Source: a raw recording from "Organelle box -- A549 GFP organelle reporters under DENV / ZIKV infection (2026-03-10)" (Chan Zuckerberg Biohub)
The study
Live A549 human lung adenocarcinoma cells, each well carrying one GFP-tagged organelle marker (NPM1, H2BC21, ACTB, SLC3A2 or G3BP1), were imaged in 3D every 6 h on a spinning-disk confocal in two uninfected wells, a dengue virus well and a Zika virus well.

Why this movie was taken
It is one field of many in a systematic collection pairing organelle reporters with label-free phase under infection; it was not chosen for what it shows. It comes from the Zika well, D1. Left panel: GFP-tagged NPM1, a nucleolus marker, as a maximum projection that may not span the full cell depth (gamma 0.7, fixed contrast, brightest parts can saturate). Right panel: the same field in label-free phase, one plane, reconstructed from brightfield. Scale 0.353 µm per pixel. Only 4 frames, at 0, 6, 12 and 18 h after the first; filming began a few hours after virus was added, dose not given. No channel reports which cells are infected. Cells can move, divide or detach unseen between frames. No bleaching, drift or focus correction.

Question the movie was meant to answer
Do the NPM1 signal, the nuclei and the cells' phase appearance change over 18 h in the Zika virus well, and if so how, compared with uninfected wells?

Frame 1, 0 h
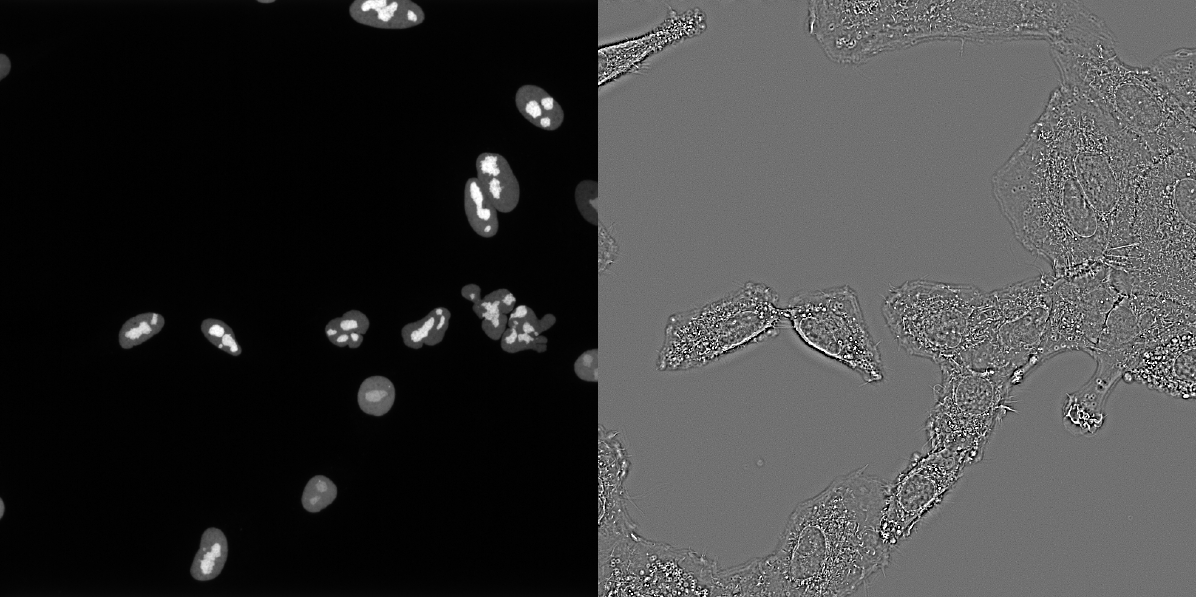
These are A549 lung epithelial cells, flat and spread in a loose sheet with open gaps. NPM1 concentrates in the granular component of the nucleolus, where ribosomal subunits are assembled, and exchanges with a dilute nucleoplasmic pool. Stress that blocks rRNA synthesis can release it: NPM1 moving into the nucleoplasm is a hallmark of nucleolar stress (PMC5133708). Zika virus replicates on ER membranes in the cytoplasm, but in other work its capsid protein reached neuronal nucleoli, and infected neural progenitors lost nucleolar NPM1 (PMC5709411). The replicating ER can also press on the nucleus. The series asks whether either effect, or cell death, appears here.

Most cells look metabolically active now: NPM1 fills one to several irregular nucleoli, four to five times brighter than the nucleoplasm, and phase shows spread, granular cytoplasm. Three rounder nuclei differ: their nucleoli are only about twice as bright as a nucleoplasm that is itself brighter than in most neighbours. Low reporter expression alone would dim both pools, so NPM1 is partitioned differently in these cells. Uninfected wells contain the same class, so it need not be viral.

Two neighbouring nuclei are deeply lobed with bud-like protrusions, yet keep well-defined nucleoli; a nucleus at the end of their row is notched and holds about four. Budded nuclei occur uninfected too, so faulty chromosome segregation explains them as well as infection does. Two isolated cells joined by a narrow contact may be sisters. A granular body on a stalk lacks NPM1 signal: it is either a process of a nucleated cell or an anucleate retracting fragment. Nothing yet identifies infected cells.

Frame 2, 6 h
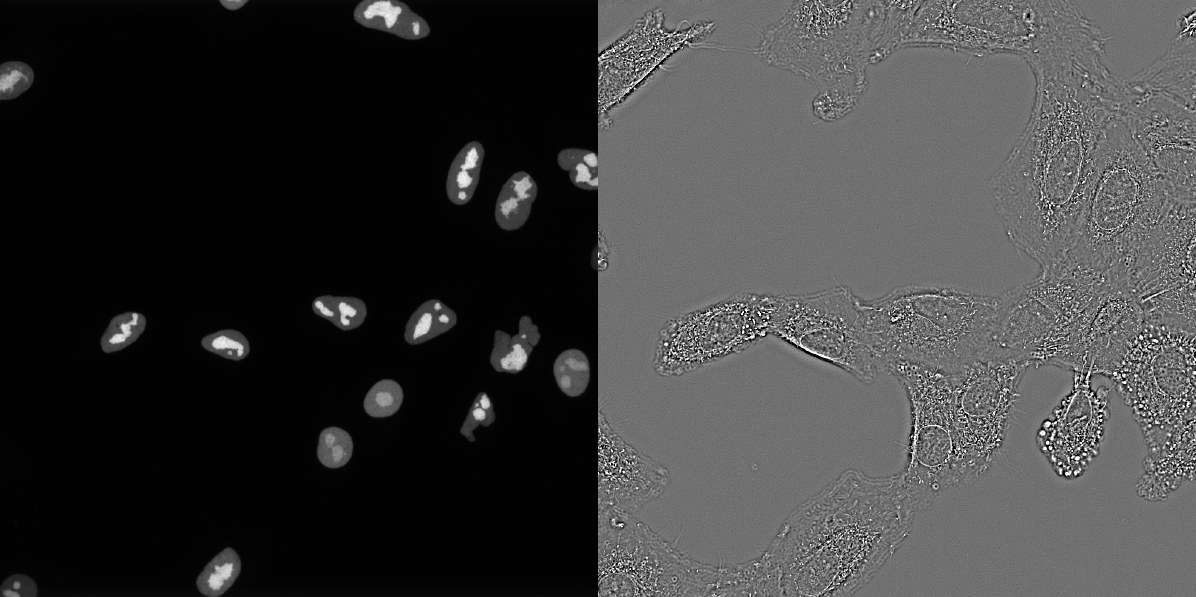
Most nucleoli keep working through this interval: NPM1 stays concentrated in irregular nucleoli across most of the sheet, with no field-wide rounding or release into the nucleoplasm. The cells migrate. Two overlapping nuclei have separated, and the isolated pair now touches the main group, where the notched nucleus has rounded off and holds two large nucleoli instead of about four, probably through fusion.

The clearest change is in the stalked body, which now holds a small, tapered nucleus with bright nucleoli, while only one lobed nucleus remains above it. The body was therefore probably part of a living cell, whose nucleus then passed through the narrow neck. The fit is imperfect: the tapered nucleus covers about 100 µm² and carries about half the NPM1 of either lobed nucleus at 0 h, so part of it may lie outside the projection, or another cell may have arrived unseen. That cell is now full of refractile vesicles, suggesting stress, vacuolation or lipid storage; an uninfected well also holds a bead-covered cell on a thin tether, so infection is not needed to explain it. The remaining lobed nucleus has one dominant nucleolus, perhaps also through fusion.

The rounder nuclei keep nucleolar NPM1 only about twice the nucleoplasmic level for 6 h, which favours a stable difference between cells in how NPM1 is partitioned over a brief cell-cycle stage. One belongs to a vesicle-laden cell that was already so at 0 h.

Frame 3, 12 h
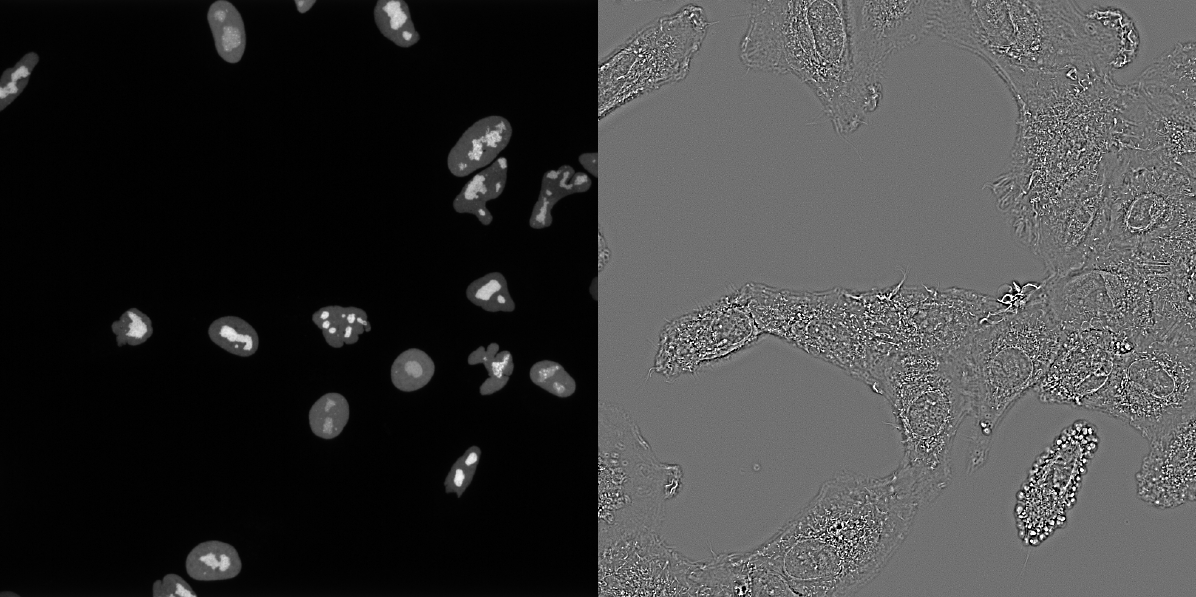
More nuclei are deformed now, while most nucleoli keep their NPM1. At 6 h, strong lobing was largely confined to the lobed nucleus and its vesicle-rich neighbour; now a nucleus in the isolated pair is knobbly, another in the sheet is scalloped, and two near the upper group are bent or carry protrusions. The original lobed nucleus has longer, finger-like lobes. Several nuclei deforming makes my chromosome-segregation explanation less sufficient. In another cell line, Zika gathers the ER beside the nucleus and bends it into a bean shape, in a minority of cells at 12 h and most by 24 h (PMC8699624), so mechanical squeezing is plausible. Crowding remains an alternative: uninfected fields hold similarly budded nuclei in comparable numbers.

The scalloped nucleus, if the same one, has exchanged two large nucleoli for about seven compact ones. Its NPM1 content is unchanged and no sister is evident, so nucleoli probably split within one nucleus rather than reassembling after mitosis. It was also notched with about four nucleoli at 0 h, so this looks like fluctuation more than one-way fragmentation.

The lobed nucleus shows the first sign of nucleolar loss: its nucleolar area has halved, from about 59 to 29 µm², the remaining nucleolus is granular, and its nucleoplasm is roughly a third brighter. Partial NPM1 release fits, although the nucleus has also contracted, which would concentrate its nucleoplasm. One weak-contrast nucleus beside it has turned granular too.

The vesicle-filled cell has severed its neck and survives alone. The other round nuclei keep their weak nucleolar contrast. Infection remains unproven.

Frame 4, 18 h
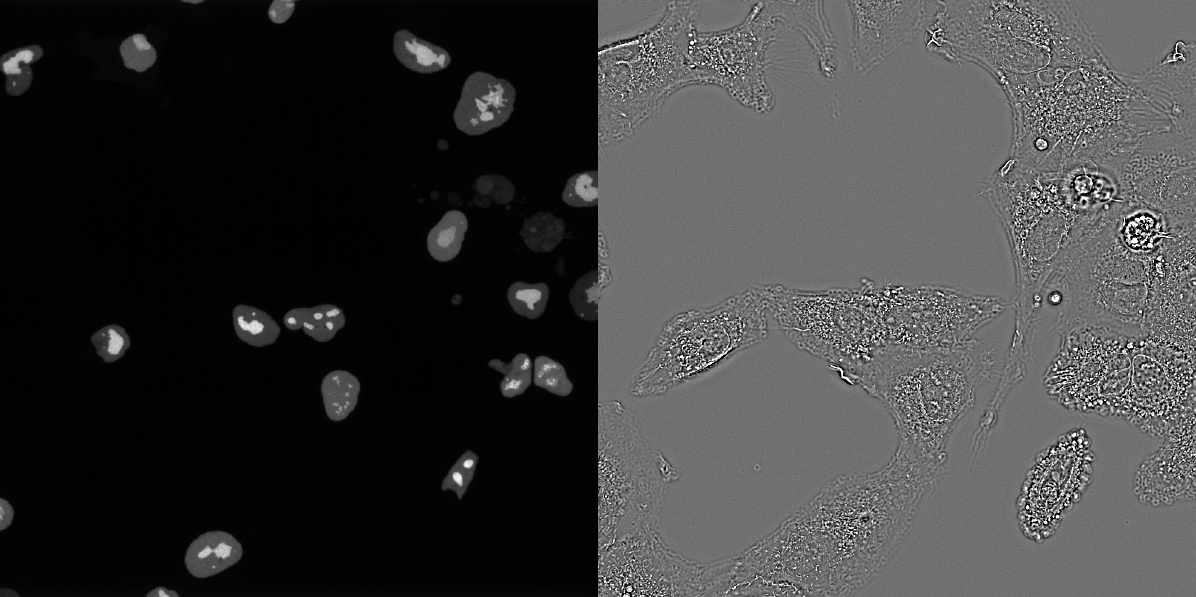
Cell death has now reached this part of the sheet. Two rounded, refractile cell bodies sit among the upper group, holding only faint, nearly diffuse NPM1, and small NPM1-containing spheres lie around them. This fits apoptotic fragmentation with loss of nucleolar structure, though rounded cells may rise partly out of the projected depth. The two bent or protruding nuclei seen there at 12 h are gone and are probably the casualties, but the death itself fell between frames.

Across the gap, a cell has probably just divided. Two adjacent cells, one cut by the field edge, carry faint NPM1 throughout their cytoplasm, as expected while daughters re-import protein scattered when the nuclear envelope broke down; pairs in uninfected wells show the same haze. The complete nucleus holds about half the NPM1 of the round nucleus seen nearby at 12 h.

Deformation did not simply keep spreading: the scalloped nucleus has a smoother but waisted outline, with about five nucleoli, and the lobed nucleus has lost several fingers, so some distortion is reversible. The lobed cell's cytoplasm has grown steadily coarser since 6 h; its neighbour, vesicle-laden at 0 and 6 h and finer at 12 h, is coarse again.

One weak-contrast nucleus now has its NPM1 in small scattered specks. Its nucleoplasm is no brighter and its size and total NPM1 are unchanged, so its nucleoli have fragmented without releasing NPM1 into the nucleoplasm, and it is unlikely to be a new daughter. Another probably migrated to the upper group, trailing a long tail. Most nucleoli remain intact, and the vesicle-filled cell survives. Zika could cause the deaths, but only infection labelling could show it.

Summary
NPM1 gathers in the nucleolar granular component, where ribosomal subunits mature, and exchanges with a dilute nucleoplasmic pool, so its pattern reports nucleolar organisation. At 0 h most of these A549 cells held bright, irregular nucleoli, although two neighbouring nuclei were already deeply lobed and three round nuclei had weak nucleoli in a bright nucleoplasm. By 6 h cells had migrated, and a nucleus had appeared in the stalked, vesicle-rich body, possibly after passing through its narrow neck. That cell had separated by 12 h and persisted to 18 h. At 12 h more nuclei were scalloped, bent or protruding; one probably carried about seven compact nucleoli after four at 0 h and two at 6 h, and the lobed nucleus had lost half its nucleolar area while its nucleoplasm brightened. By 18 h two cells of the upper group had rounded up with faint, nearly diffuse NPM1, and small NPM1-containing spheres lay nearby, consistent with apoptosis. Elsewhere two adjacent cells with cytoplasmic NPM1 were probably new daughters. The scalloped and lobed nuclei had partly smoothed, while one round nucleus now held scattered NPM1 specks. Most surviving cells kept concentrated nucleolar NPM1 throughout.

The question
The movie answers this partly. Within this field, NPM1, nuclear shape and phase appearance all change, but unevenly from cell to cell. In the bright-nucleolus cells the nucleolar-to-nucleoplasmic ratio stays near 4.5 from 0 to 18 h, so there is no field-wide NPM1 release. Nuclear deformation exists at 0 h, involves more nuclei at 12 h, then partly reverses. Vesicle-laden cytoplasm is present from 0 h; rounded, apparently dying cells appear only at 18 h.

Four fields from the two uninfected wells show much the same range. Their ratio in bright-nucleolus cells is 3.7 to 4.9; weak-contrast nuclei, budded nuclei (0 to 6 per frame, against 2 or 3 here), a vesicle-covered cell and recently divided pairs with cytoplasmic NPM1 all occur without virus. What those four fields did not show is the rounded, refractile bodies with diffuse NPM1. Two deaths in one field cannot establish a Zika effect: infected cells are unmarked, each condition is only one or two wells, and 6 h gaps hide the events. In other work wild-type A549 cells given a low Zika dose did not lose confluency over six days (PMC7349056), so death this early would need explaining.

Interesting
1. Nuclear lobing is partly reversible and mostly coexists with organised nucleoli. Cytoskeletal or ER forces could be moulding a compliant nucleus; segregation errors could explain the earliest lobes, and budded nuclei also occur in uninfected cells. The shape changes are clear, the cause is not. Lamin, microtubule and viral NS3 or envelope staining, with imaging every few minutes, would separate these.

2. Some nuclei keep nucleoli only twice as bright as their nucleoplasm, instead of four to five times, for at least 12 h. The same stable class in an uninfected field points to a standing difference between cells, such as the tagged protein or rRNA synthesis, rather than infection; low expression alone would not brighten the nucleoplasm. One later developed scattered specks with no rise in nucleoplasmic NPM1, which suggests fragmentation rather than release. I am moderately sure that nucleus is the same one. Nascent-rRNA labelling, fibrillarin staining and a cell-cycle reporter would test it.

3. The lobed nucleus lost half its nucleolar area between 6 and 12 h as its nucleoplasm brightened and its cytoplasm coarsened. Infected neural progenitors lose nucleolar NPM1 in other work (PMC5709411), so this cell is the field's best candidate for nucleolar stress, but nuclear contraction could brighten the nucleoplasm too. It is one cell. Viral RNA labelling, lipid and lysosome dyes and a full-depth measurement of NPM1 would help.

